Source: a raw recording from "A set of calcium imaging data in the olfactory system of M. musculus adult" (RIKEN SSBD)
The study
In vivo two-photon GCaMP imaging of the adult mouse olfactory system (sensory neurons, their axon terminals in glomeruli, mitral/tufted cells), comparing activity during nasal airflow and during odors at several dilutions.

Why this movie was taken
It is one trial of a concentration series with blank trials and two odors, octylamine and 'Pna' (probably phenethylamine). Here the odor is octylamine 1:100 (read from the file label) in a tracheotomized mouse with artificial sniffing, one cycle per 0.6 s (inferred). GCaMP3 is in mitral/tufted cells, probably dendrites in glomeruli (inferred). Both panels show the same 509 x 24 µm strip, 0.66 µm per displayed pixel. Top, gray: fluorescence, lightly smoothed. Bottom: dF/F against the mean of 48-53 s, 4 µm blur: black no change, red +30%, yellow +80%, white +150% or more, blue -25%, cyan -50%. 207 frames, 0.106 s apart, each the mean of 3 scans, from 48.0 to 69.8 s of a 73 s recording. Stimulus times were not recorded; odor onset near 55 s is inferred, offset unknown. No breathing trace, motion or bleaching correction; detector offset not subtracted.

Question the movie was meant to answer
Does calcium signal in the strip change during the odor trial, and if so where, when and in which direction, and does it follow the sniff cycle?

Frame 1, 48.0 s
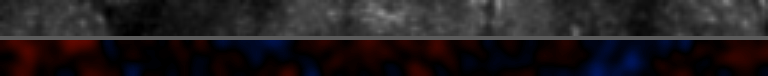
The strip probably crosses several glomeruli of the olfactory bulb, the neuropil balls where sensory axons carrying one receptor type release glutamate onto the apical dendrites of mitral and tufted cells. Local periglomerular and short-axon cells inhibit both sides of this synapse, so an odor can excite some glomeruli and suppress others. GCaMP3, probably in the mitral/tufted dendrites, brightens when spikes and synaptic input let calcium in, though slowly enough to smooth out fast firing. Because the mouse is tracheotomized, a pump draws air through the nose about every 0.6 s. In other work airflow alone can drive sensory neurons, so this trial can test whether octylamine, an amine, adds to, suppresses or re-times a sniff-driven rhythm.

At 48.0 s, about 7 s before the inferred odor onset, the dendrites appear to be at rest. Finely mottled, brighter stretches, each tens of micrometres or more across, fit dendritic tufts, and the darker gaps between them could be poorly labelled tissue or vessels. Calcium deviates only weakly from baseline, with slight rises at one end of the strip and slight dips elsewhere. Those patches could be spontaneous or sniff-linked activity, or noise and small tissue movement; one frame cannot distinguish them.

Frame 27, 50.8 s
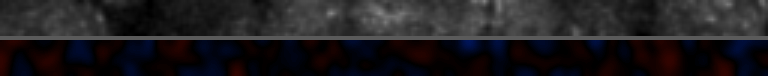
The dendrites remain in their pre-odor state, but that state is rhythmic: calcium rises and falls about every 0.6 s around an unchanged mean. The central tuft and the opposite end crest near 48.5, 49.1, 49.7 and 50.2 s and are climbing again at 50.8 s, each swinging only about 5% to either side of rest. The separate end tuft keeps the same beat. The spacing matches the artificial sniff, so air drawn through the nose is probably driving sensory axons weakly in many glomeruli at once. In rats, some mitral/tufted cells likewise take up the rhythm of plain nasal airflow (PMC3027679).

The glomeruli differ. The tuft beside the dark region swings only about 2%, and the tuft across the narrow gap from the central region hardly at all. Fluorescence changes in proportion to dendritic labelling, with almost no sideways displacement. Both points favor calcium over tissue movement, though movement in depth could still contribute. An octylamine response would have to exceed or outlast this small, steady rhythm.

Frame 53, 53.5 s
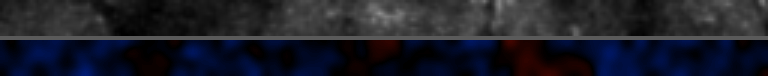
The dendrites keep the same weak 0.6 s rhythm, with no lasting odor-like response. The central tuft crests near 50.9, 51.5, 52.1, 52.7 and 53.3 s and sinks to about 5-7% below rest between crests; the separate end tuft and the opposite end rise and fall with it. Spacing this regular fits a pump better than free tracheal breathing, and no slower rhythm rides on it. Airflow-driven glutamate release is therefore the likeliest source, with tissue movement in depth a weaker alternative.

The tuft across the narrow gap hardly takes part: it stays within about 2-3% of rest and stands out at 53.5 s mainly because its neighbors have dipped. A movement of the whole tissue would be expected to modulate this well-labelled tuft too, so its flatness suggests that its receptor type responds little to airflow alone.

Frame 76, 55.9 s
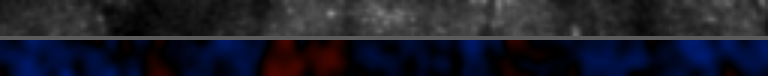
The mitral/tufted dendrites hold the 0.6 s rhythm until the last moment, when one tuft breaks from it. The central tuft, separate end tuft and opposite end crest together near 53.9, 54.5, 55.0 and 55.7 s, each by about 3-7%, and are back in a trough at 55.9 s. Nothing changes at the inferred odor onset near 55 s, so either odor has not yet reached the epithelium or it is too dilute to drive these glomeruli.

At 55.9 s, a stretch about 50 µm long, beside the dark region and next to the central tuft, is about 5% above rest while the rest of the strip that keeps the beat sits about 3-6% below. This tuft swings only about 2% in the rhythm, so its rise is small but out of step. Its glomerulus-like size and timing, just as the next sniff-linked rise is due, could fit the start of octylamine drive through one receptor type, though it must persist to count as a response.

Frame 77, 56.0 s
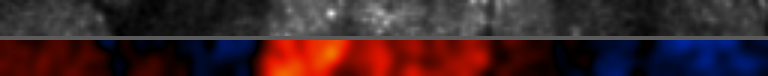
The mitral/tufted dendrites in the middle of the strip now take up calcium in a sudden, larger burst, the first candidate octylamine response to exceed the pre-odor rhythm. The tuft that had just separated from that rhythm climbs from about 5% to 35% above baseline within 0.1 s. The adjoining central tuft swings from slightly below rest to about 20% above it, so the active region now spans about 150 µm.

Such a steep rise suggests synchronized glutamate release from sensory axons, followed by dendritic spikes and calcium entry. It begins from a trough, just when the next sniff-linked rise is due, as expected if this sniff carries the odor in. The first tuft may lead because its receptor type is driven sooner or harder.

The burst stops near the dark borders. The separate end tuft rises only about 8%, and the opposite end sits about 8% below rest. This argues against a uniform shift but does not exclude local movement. Persistence, and whether the dip is inhibition, remain untested.

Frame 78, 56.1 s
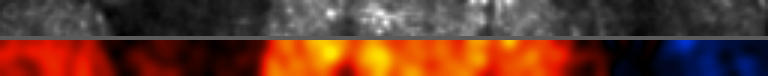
Calcium entry spreads to more mitral/tufted dendrites within one 0.1 s step, so the burst is now a multi-glomerular response well beyond the pre-odor rhythm. The first tuft and the central tuft, which has caught up, average about 50% above baseline, with the brightest dendrites near 75%. The stretch across the narrow gap jumps from near rest to about 40%, widening the active region to about 200 µm, and the separate end tuft climbs to about 25%.

This staggered recruitment over about 0.2 s could reflect one odor-laden sniff driving different receptor types with different delays, with stronger inputs crossing threshold first. Spread from one tuft to its neighbors is less likely to explain the separate end tuft, which rises across a dark region that changes little. The dendritic texture brightens in place, favoring calcium over sideways movement.

The opposite end stays about 8% low, although by the pre-odor rhythm it should now be rising. Fast inhibition recruited by the active glomeruli could cancel its airflow drive, but one missed rise could also come from movement.

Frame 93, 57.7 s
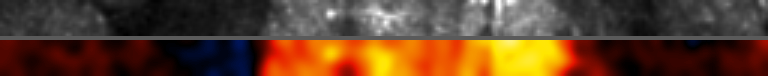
The middle glomeruli now hold an odor-like response: their mitral/tufted dendrites have stayed well above rest for about 1.7 s, and calcium rises and falls on top of that elevation. The central tuft crests near 56.3, 56.8 and 57.4 s and sags near 56.5, 57.1 and 57.7 s, continuing the 0.6 s pre-odor beat. Each sniff probably brings a fresh volley of glutamate before GCaMP3 calcium signals have fully decayed.

The tuft across the narrow gap, which barely followed airflow before, becomes the strongest, averaging about 140% at 56.8-56.9 and 57.5 s. From the second wave the glomeruli crest in order, the first tuft leading the central one by up to 0.1 s and the tuft across the gap following slightly later, as expected from receptor types driven at different sniff phases.

The separate end tuft peaks near 45% at 56.8 s, reaches only about 28% on the next sniff and is under 10% by 57.7 s, perhaps through adaptation or inhibition. The opposite end does the reverse: it skips a crest, falls about 10% below rest until 56.6 s, then crests at 7% and 17%. That sequence could be transient inhibition followed by weak late excitation.

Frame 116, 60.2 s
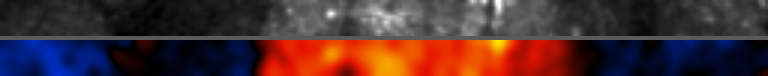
Octylamine's effect now splits by glomerulus: the middle mitral/tufted dendrites stay excited while the separate end tuft goes from excitation to suppression. That tuft falls through rest near 58.2 s and settles about 12% below it by 59.5-60.2 s. Its 0.6 s rhythm, about 5% either side of rest before the odor, shrinks to about 1% or less, although its neighbors keep the beat. Adaptation alone could end excitation, but a fall below baseline with loss of the sniff rhythm suggests added inhibition, probably from interneurons recruited by active glomeruli, or lost airflow-driven input. Slow focal drift would not remove the rhythm.

The tuft across the narrow gap weakens sniff by sniff, its crests falling from about 120% at 58.1 s to 85%, 70% and 55% by 59.9 s. The central tuft's crests, about 80-90%, barely decline, so it takes the lead from 58.6 s; both are in a trough at 60.2 s. Faster adaptation or stronger inhibition could explain this change of leader. The opposite end crests at about 13-15% until 59.4 s, then weakens, so it is probably excited slightly by odor above its airflow rhythm.

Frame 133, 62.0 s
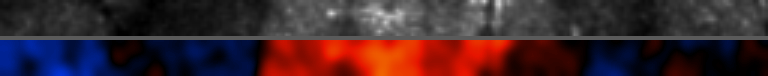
The middle glomeruli are still being driven sniff by sniff, but octylamine's response is narrowing to the central tuft. Its mitral/tufted dendrites crest near 60.4, 61.0 and 61.7 s at about 75-80% above rest, with the brightest dendrites near 90-100%, and fall to about 30% by 62.0 s. That 0.6 s spacing continues the pre-odor beat, with incomplete clearing of calcium between cycles. The tuft beside the dark region, at about 50%, still crests slightly earlier than the central one.

The tuft across the narrow gap keeps the beat while losing strength: its crests shrink from about 40% to 30% and 20%, and it is about 7% above rest at 62.0 s. Because the central crests persist, odor probably still arrives, so this decline suggests adaptation or inhibition particular to that glomerulus.

The separate end tuft stays about 12% low with almost no ripple, while the opposite end still crests at about 10-14% on each sniff. Sustained inhibition or lost sniff drive would fit; movement of the whole strip would not, because it should have left a ripple in the end tuft.

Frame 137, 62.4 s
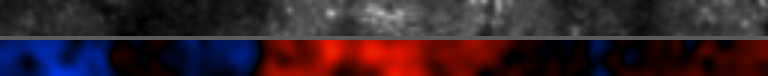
The central glomeruli pass through one more sniff-locked calcium wave, but a weaker one. Mitral/tufted dendrites in the central tuft climb from about 30% above rest to nearly 40% at 62.2 s, then fall to about 20% by 62.4 s. The tuft beside the dark region rises from about 22% to 35% in 0.1 s, then sinks to 17%. The wave arrives on time, about 0.6 s after the last, but its crest is only half the earlier 75-80%, so odor drive is probably adapting, being inhibited, or ending; one cycle cannot say which.

The fall is no faster in absolute terms than in earlier cycles, so movement is not needed to explain it. GCaMP3 is slow, but in other olfactory bulb work it still shows reduced inhalation-linked signals (PMC4429559).

The tuft across the narrow gap no longer joins and sinks to near rest. The opposite end crests at about 14% with this wave, so sniffs are still reaching the bulb. The separate end tuft stays about 12% low without a matching wave, consistent with sustained inhibition or lost sniff input.

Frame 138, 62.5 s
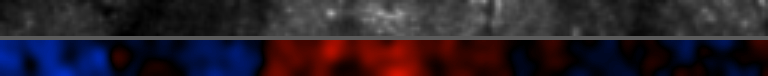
The central dendrites are still losing calcium after the last sniff-locked wave, with no new volley of input yet. The central tuft slips from about 20% to 11% above rest, with its brightest dendrites near 20%, and the tuft beside the dark region also falls to about 11%. The opposite end sinks from about 6% above rest to around rest, so all three fall together, as in the shared rhythm.

This level is already well below any trough since the response began; the central tuft never fell under about 30% between earlier sniffs. Less calcium is being carried from one sniff to the next, as expected if odor drive is weakening or ending.

The middle glomeruli still hold a small residual elevation. The tuft across the narrow gap sits around rest, and the separate end tuft remains about 11% low, so its suppression outlasts the central wave. Whether the next peak recovers will help separate fading drive from an ordinary trough.

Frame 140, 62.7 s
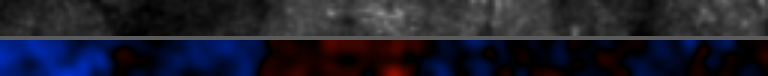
The central mitral/tufted dendrites keep clearing calcium, and no new sniff-driven volley has appeared even though one is due. The central tuft fades from 11% to about 1% above rest, with only small patches near 8%, and the tuft beside the dark region drops to about 3%. From the crest at 62.2 s the two tufts decay smoothly, with a time constant of roughly 0.2-0.3 s, as expected when calcium is extruded and GCaMP3 unbinds without fresh glutamate input. That is also how fast a real calcium signal can fall in these dendrites.

A 0.6 s rhythm predicts another peak near 62.8 s, and dendrites should already be climbing. The missing rise favors weakening or ending odor drive over an ordinary trough, but a delay of a frame or two would look the same.

The separate end tuft remains about 12% low, so its suppression does not lift as central excitation fades. Slow recovery from inhibition could explain this, as could focal drift.

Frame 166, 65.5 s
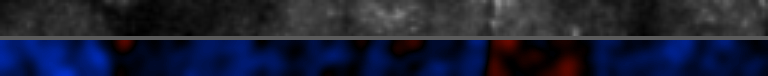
The central mitral/tufted dendrites have lost their large sniff-driven calcium waves, so octylamine excitation has effectively ended there. By 63.1 s the central tuft and the tuft beside the dark region have gone from slightly raised to about 5% below rest, and they stay low through 65.5 s apart from small raised patches. Odor removal, adaptation or inhibition could each stop the volleys.

More than the odor response is missing. The weak airflow rhythm, about 5% either side of the mean before the odor, is down to about 1-2% in the central tuft and almost absent in the separate end tuft, which stays about 12% low. The opposite end meanwhile keeps its full 0.6 s swing, cresting near 63.5, 64.0, 64.6 and 65.2 s, so sniffs continue. The excited glomeruli are probably refractory to airflow for now, through desensitized sensory neurons, presynaptic inhibition or inhibited dendrites. Tissue movement should not spare them so selectively.

The small undershoot could share that cause, but the poorly labelled dark region is about 5% low too, so focal drift may contribute. The tuft across the narrow gap lies at rest.

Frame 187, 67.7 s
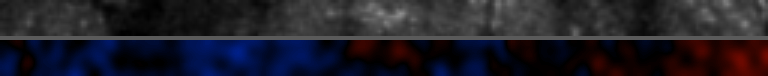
The weak airflow rhythm returns to mitral/tufted dendrites that had lost it, with no renewed octylamine response. The central tuft again swings between rest and about 7% low. The separate end tuft, steady near 12% low until now, begins to cycle: crests of -7%, -5% and -4% near 66.4, 67.0 and 67.7 s, with lows still near -10%. Waning inhibition or recovering sensory drive would bring back both its level and its rhythm; one-way drift would bring back neither. Recovery is partial and differs between glomeruli, because the tuft beside the dark region stays flat, about 5% low.

The tuft across the narrow gap, almost silent in the pre-odor rhythm, now shows small highs of about 4%, 6% and 9% near 66.1, 66.7 and 67.3 s, when the opposite end is low. At 67.7 s the opposite end crests at about 6% while that tuft is at rest. They are roughly half a cycle apart. Glomeruli driven at different sniff phases could do this, but so could tissue rocking with the pump.

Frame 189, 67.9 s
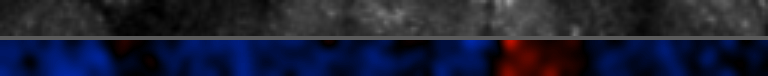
The weak rhythm passes through one half cycle, with different glomeruli high at opposite ends of it. The opposite end falls from about 6% above rest to 4% below within 0.2 s, while the tuft across the narrow gap climbs from rest to about 8%. Seen in consecutive frames, the handover supports opposed phases, though less than a full cycle is covered.

The rise fills about 55 µm and ends at the gap, as expected if one glomerulus receives airflow-driven input at its own sniff phase. Its brightest rim, about 20%, hugs the gap edge beside a dimmed strip, so tissue rocking could contribute there. The speed of the swing does not decide it, because calcium in the central dendrites cleared nearly as fast after the odor.

The central tuft goes from rest to about 7% low and the separate end tuft from 4% to 10% low, in step with the opposite end. Both are back on the shared airflow beat, so a single crest near rest overstates how far the end tuft has recovered.

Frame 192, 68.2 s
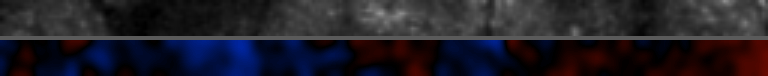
The mitral/tufted dendrites complete the return half of the weak rhythm. The tuft across the narrow gap falls from about 8% above rest to about 1% by 68.2 s, while the opposite end climbs from 4% below rest to 5% above. This end was last high at 67.7 s, so the interval is close to one sniff and supports a 0.6 s cycle with opposed phases.

The central tuft rises from 7% low to rest, consistent with returning airflow drive rather than renewed octylamine excitation. The separate end tuft moves from 10% low to about 2% low with the same crest, so part of its rise at 67.7 s was also the beat. The bright rim beside the gap fades as its neighbors brighten, so tissue rocking may still contribute there.

The remaining 10-15% dip lies mainly in poorly labelled tissue beside the nearest tuft and does not follow the beat. Slow focal drift is a likelier cause there than glomerulus-specific inhibition.

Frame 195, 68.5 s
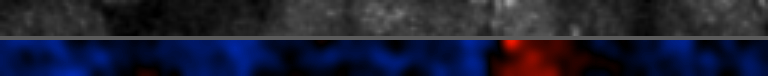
The tuft across the narrow gap begins another cycle of the weak rhythm. Its mitral/tufted dendrites go from about 1% above rest at 68.2-68.3 s to 9-12% at 68.4-68.5 s, across about 60 µm. This tuft was last high at 67.9 s, so consecutive frames now cover one full cycle of about 0.6 s, firmly supporting sniff or pump timing. Airflow-driven glutamate release onto one glomerulus could produce the rise, long after the octylamine response ended.

The opposite end drops over about 0.3 s, from 5% above rest to 6% below, a swing no larger or faster than its pre-odor rhythm. It therefore needs no new explanation. The gap tuft's swing is less secure: most of it comes in one 0.1 s step, and the strongest brightening again hugs the gap edge, at about 25%, so tissue rocking may add to a smaller calcium signal there.

The separate end tuft sinks again to about 9% low and the central tuft to 7% low, both on the shared beat, so neither has settled at its baseline.

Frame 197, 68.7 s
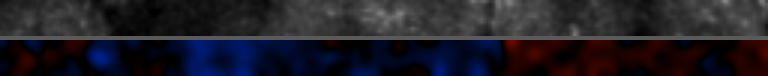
The mitral/tufted dendrites swing back through the return half of the weak rhythm, much as they did before 68.2 s. The tuft across the narrow gap fades over 0.2 s from about 12% above rest to 4%. Over the same steps the opposite end climbs from 6% below rest to slightly above it. This end was last high at 68.2 s, so the handover has repeated at roughly the sniff interval.

The separate end tuft rises in step, from 9% low to around rest. It has now neared rest with the opposite end at 67.7, 68.2 and 68.7 s, so each approach is a crest of the shared beat. Its mean is nevertheless only about 5% low, about half its earlier dip, and the beat itself is back, which fits partial recovery from suppression. Distant glomeruli shared this phase before the odor too.

The central tuft stays about 3% low, and the local dip beside the dark region persists at 10-15% without following the beat, fitting slow focal drift.

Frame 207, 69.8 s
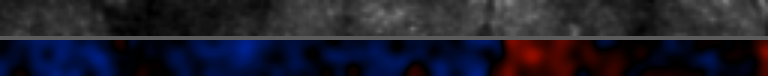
The mitral/tufted dendrites end the trial in the weak airflow-like rhythm, with the tuft across the narrow gap cycling around a slightly raised mean. It climbs from about 3% at 68.9 s to 11% at 69.1 s, falls back to 4% at 69.4 s, and reaches 10-12% by 69.6-69.8 s. The opposite end dips to about 6% low at 69.1 s, crests near 8% at 69.4 s, then falls back to rest.

The two remain nearly opposed, overlapping only briefly at 69.5 s. The tuft's higher mean could be calcium carrying over between sniffs, a slow focal shift or a late change in airflow drive; it is not a new odor response.

The separate end tuft reaches rest at 68.8-68.9 s and nearly does so at 69.5 s, ending about 7% low, and the central tuft shows no renewed waves. Overall, octylamine drove a nearly 7 s, sniff-paced excitation of the middle glomeruli, while the end tuft was excited, suppressed and then partly restored. The loss and return of its airflow rhythm make reduced input or inhibition likelier than drift or bleaching.

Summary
In the olfactory bulb, sensory axons carrying one receptor type release glutamate onto mitral/tufted dendrites within a glomerulus, and local interneurons restrain that input. GCaMP3, probably in these dendrites, reports the resulting calcium with some lag. From 48 to 55.8 s most tufts swung about 5% around rest every 0.6 s, probably driven by airflow; the tuft across the narrow gap hardly did. At 55.9-56.1 s, on a sniff-linked rise, calcium climbed steeply to about 40-50% in the middle glomeruli and 25% in the separate end tuft, while the opposite end dipped about 10%. Eleven waves 0.6 s apart then rode on a sustained elevation. The tuft across the gap led, near 140% at 56.8-57.5 s, but faded by 62.0 s; the central tuft still crested at about 75% at 61.7 s. The end tuft fell below rest from 58.2 s and settled about 12% low. Central waves weakened at 62.2 s and were gone by 62.8 s. The airflow rhythm was then reduced in the central and end tufts and returned from about 66 s.

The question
Calcium clearly changes: the middle glomeruli rise from 55.9-56.1 s and stay up for nearly 7 s. The end tuft rises to about 45%, then falls about 12% below rest; the 62.4 s frame shows this alongside central excitation. The opposite end dips briefly, then shows weak crests of 10-17%. A blank trial from the same mouse has the 0.6 s rhythm but none of these odor-sized responses, and trials at 1:2700 and 1:8100 repeat the middle excitation and the opposite-end dip, so octylamine is the likely cause.

Calcium follows a 0.6 s cycle before, during and after the response, and the odor burst starts when the next rise is due. This matches the inferred sniff, though no pump trace exists. Movement is an unlikely main cause: the pre-odor changes scale with labelling, lateral shifts are under about 0.5 µm, and the rhythm disappears selectively in the suppressed end tuft. Movement in depth could still add ripple.

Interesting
1. The end tuft switched from excitation to suppression during odor and lost its airflow rhythm. At 1:2700 and 1:8100 it stayed excited throughout and dipped only afterwards; in the blank it did neither. Stronger odor may recruit inhibition that overrides its input. In awake mice, nearly half of mitral/tufted glomeruli first gain and then lose response as concentration rises (PMC11908152). I am fairly sure of the switch, but not whether it arises from interneurons, presynaptic inhibition or depolarization block of sensory neurons. Axon-terminal imaging and local GABA-receptor block would test it.

2. Neighboring glomeruli adapted differently: the tuft across the gap peaked highest but faded by 62.0 s, while the central tuft kept responding. At the two weaker dilutions the gap tuft held crests of about 70% to near the end, so its fading depends on concentration. Receptor desensitization or inhibition could do this. Imaging axon terminals and dendrites together across dilutions would locate its source.

3. After the odor, airflow drive was nearly absent in the end tuft and reduced in the central tuft for about 3-4 s while the opposite end kept it, as if recently driven glomeruli were refractory. Separately, the tuft across the gap gained a late rhythm opposed to the others (67.9, 68.2 and 68.5 s). Its bright gap edge makes tissue rocking possible, so my confidence in a neural origin for that part is low. A calcium-insensitive dye, recorded pump phase and stopped airflow would separate these.

